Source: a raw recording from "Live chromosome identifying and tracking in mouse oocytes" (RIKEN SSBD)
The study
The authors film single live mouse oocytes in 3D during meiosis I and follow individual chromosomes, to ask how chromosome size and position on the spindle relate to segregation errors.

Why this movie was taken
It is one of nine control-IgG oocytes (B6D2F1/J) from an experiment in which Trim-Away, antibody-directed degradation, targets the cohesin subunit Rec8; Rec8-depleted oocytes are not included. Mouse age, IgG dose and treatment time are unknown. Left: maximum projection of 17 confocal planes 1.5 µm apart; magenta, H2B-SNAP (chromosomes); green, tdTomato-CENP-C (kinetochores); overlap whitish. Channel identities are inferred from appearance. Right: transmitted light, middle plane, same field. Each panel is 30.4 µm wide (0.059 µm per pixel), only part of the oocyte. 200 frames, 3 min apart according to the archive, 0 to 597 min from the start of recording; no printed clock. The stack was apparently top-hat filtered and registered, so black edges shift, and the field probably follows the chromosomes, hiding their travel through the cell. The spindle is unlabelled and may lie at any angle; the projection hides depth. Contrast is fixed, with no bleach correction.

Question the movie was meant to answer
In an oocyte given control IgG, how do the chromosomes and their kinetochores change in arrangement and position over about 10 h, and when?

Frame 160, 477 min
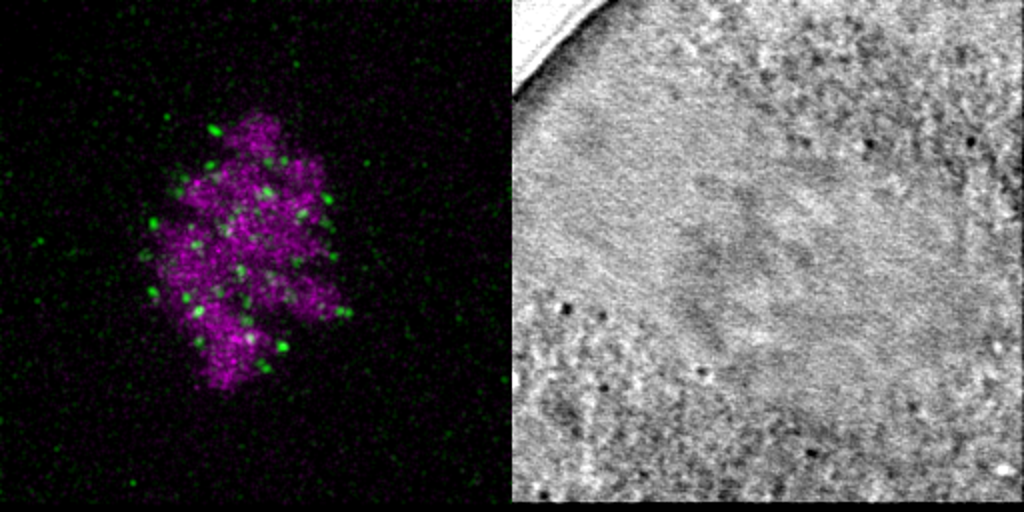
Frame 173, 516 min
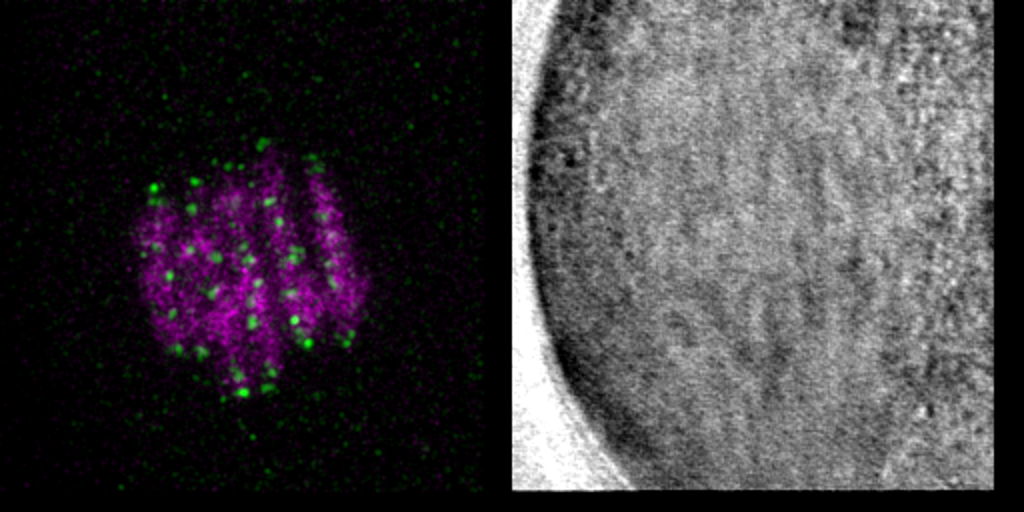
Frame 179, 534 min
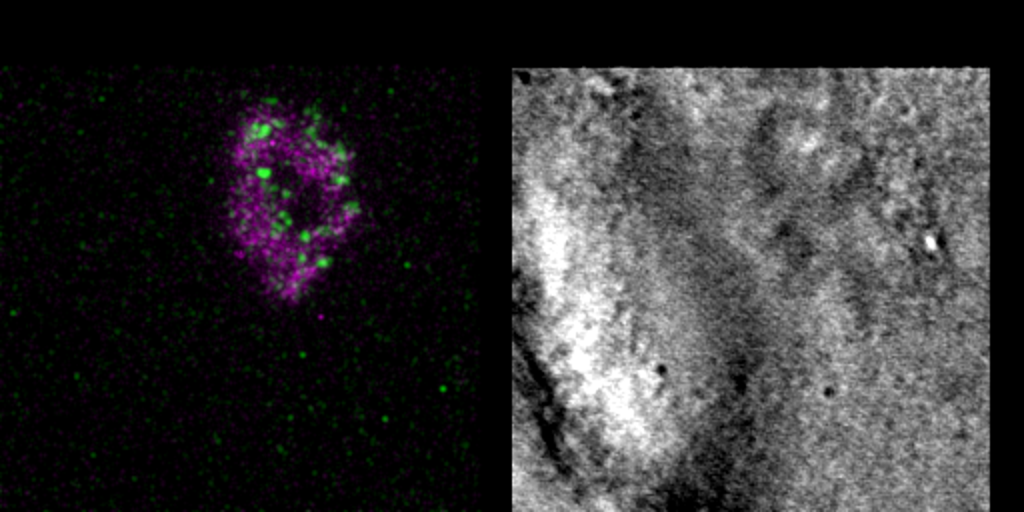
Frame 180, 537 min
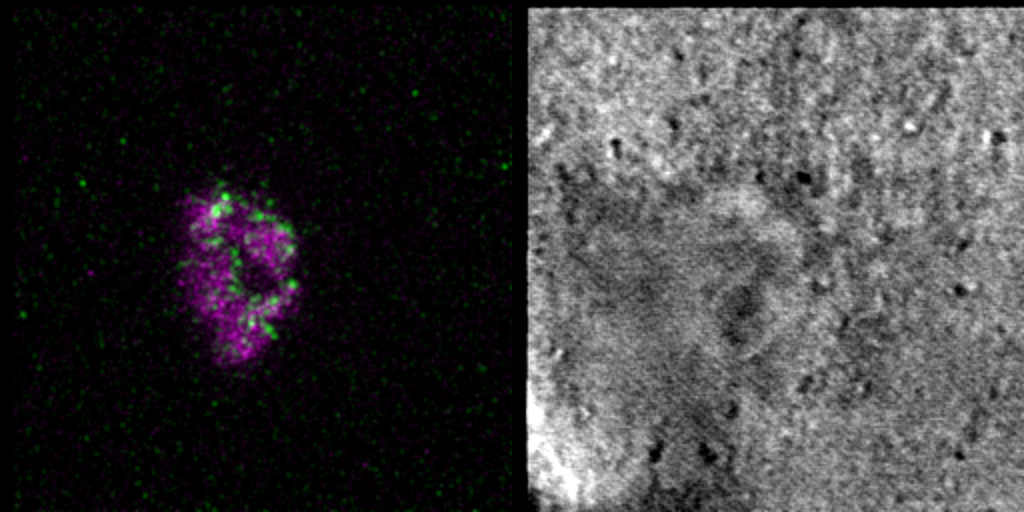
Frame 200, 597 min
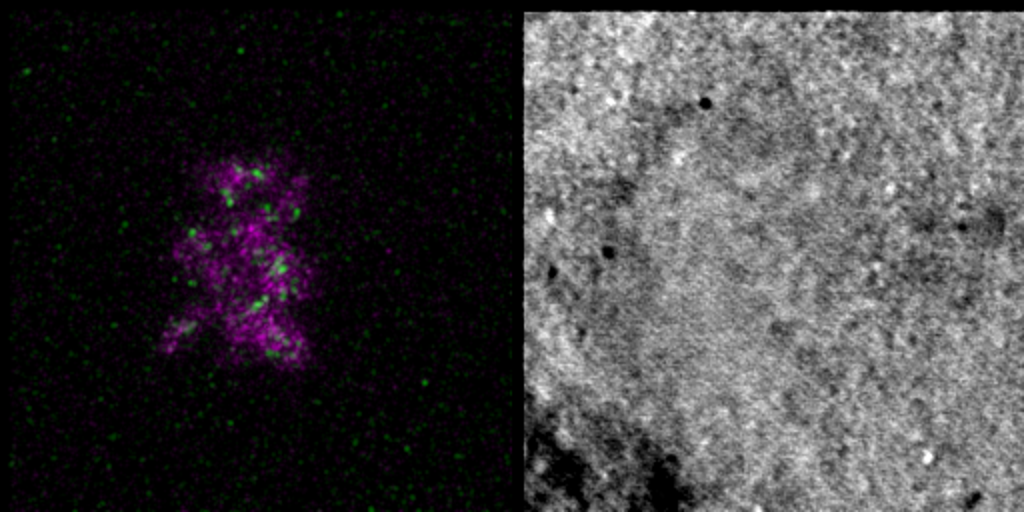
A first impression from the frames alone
The anaphase I spindle swings from nearly parallel to nearly perpendicular to the cortex within about 6 min of the sets parting. Seen: the line joining the two sets runs almost along the nearest surface at 519 min and nearly perpendicular by 525 min, a turn of about 75 degrees. The chromosome arms turn with it, but the nearby surface does not. Known: most mouse oocytes start anaphase I with the spindle perpendicular (PMC6168559); rotation from parallel is well described in meiosis II. Inference: this oocyte corrects its orientation during anaphase, perhaps because one set is captured by the cortex or a one-sided furrow pushes on the midzone. The axis pointed at the cortex around 348 to 402 min, so an earlier orientation was lost and then regained.

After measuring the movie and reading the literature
Dividing egg spindle turns towards the cell surface
In 2 of 4 filmed mouse eggs the chromosomes began to separate along the cell surface, and the separating figure then turned to point roughly at that surface within about 6 to 12 minutes; the cause was not tested.

Two tests the claim needs could not be made: a 3D angle, since only projections exist, and whole-oocyte rotation by an independent landmark, since texture matching failed even on quiet frame pairs. Its first version even gave an apparent -65° turn, not reproduced with masking.

In 2 of 4 movies the anaphase I chromosome sets part along the nearby surface and the figure then turns towards it. In the main movie the set-to-set axis stands at 104° at 519 min, 33° at 525 min and 29° at 528 min, robust to threshold. Chromosome arms turn the same way, 109° to 27° and 15°. At the start the axis lies 82-87° from the surface normal. Its end depends on the surface chosen: 4° off the normal by the outer line, read by hand, but 26-37° by the inner line beside the cleft. 'Nearly perpendicular' is therefore too strong; 'turned towards the surface' holds by both. In L4, filmed the same day, the axis goes from 119° to 7° in 12 min against a normal of 6-9° at onset. L9 shows no such turn, and L16 cannot be tested because one set leaves the field.

Projection could distort the angles. If the oocyte separated as fast as L9, the axis would be tilted about 37° at 525 min, and the 3D turn would still be about 75°; the cortex's own tilt is unknown. Registration moves the field but cannot turn two sets in one frame.

The reader also said an earlier orientation was lost and regained. In this oocyte, axis measures lay 0-34° from the surface normal at 435-489 min and 72-89° by 507-519 min, with one frame at 55°. L4 was 36-90° off in every measurable frame, so the loss is seen in 1 of 2.

A near-side cleft accompanies the turn in both oocytes. Whether a captured pole, the furrow or something else turns the spindle is untested.

The behaviour is known. PMC6168559, opened, describes non-perpendicular meiosis I spindles with a near-side furrow, and 13 oocytes in which a pole anchors to the cortex after anaphase onset and a small polar body follows; it cites an earlier report of 90° rotation after anaphase. PMC3179692 gives the meiosis II version. The source paper was not available. What remains is a time course and one possible pre-anaphase loss of orientation.

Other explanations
1. Whole-oocyte roll in the image plane: about 5%. It would turn axis and local normal together; the axis turned 71° clockwise, while the normal moved +16° by the outer line or about -26° by the inner line, so up to about 26° of the turn could be shared on the inner-line reading. Texture matching recovered a synthetic 40° turn but no reliable peak in real neighbouring frames, so it neither supports nor excludes this.
2. Depth tilt or out-of-plane roll: about 12% as main cause. If this oocyte separated as fast as L9, the axis would be tilted about 37° at frame 176; the 3D turn would then still be about 75°, but the angle to the cortex is less certain because the surface's own tilt is unknown. The left set dims, which suggests depth motion.
3. Registration or stage jumps: under 2%; translation cannot change the angle between two sets in one frame.
4. Active orientation sensing apart from furrow and protrusion: about 10%, untested.

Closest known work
Nearest opened: PMC6168559. Same: untreated mouse oocytes in meiosis I, spindles not perpendicular to the cortex at anaphase onset, early near-side furrow, and, in 13 where one pole anchors to the cortex after anaphase onset, protrusion and a small polar body (Fig. 8f, described in caption and text; figure not seen). Its introduction attributes to Elbaz 2010 a parallel meiosis I spindle that 'then rotates through 90° following anaphase' (paper not opened; search a check did not find it). Differs: no angle-against-time trace in the passages read; spindles labelled there.
PMC3179692 (opened): unilateral furrow plus cap protrusion rotate the spindle, meiosis II.
PMC8448345 (opened in passages; abstract): meiosis II rotation by RhoA and Cdc42 forces.
PMC7341875 and PMC3256179, opened in passages: no anaphase I rotation found there.
Left as new: at most the time course, and one oocyte's loss of orientation before anaphase.

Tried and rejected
Texture correlation for whole-oocyte rotation: a first version gave -65° for frames 174-175, which would favour a whole-cell turn; a masked version gave +4° for that pair and equally weak peaks at random angles in quiet pairs, so neither is used. Circle fits to the cortex were unstable (radii 1-5360 µm). K-means axes before the sets part follow plate shape. L4 frame 153 was dropped because one set is nearly lost. L4 arms at frame 152 have coherence 0.02 and were not used. The first script failed on a missing module.

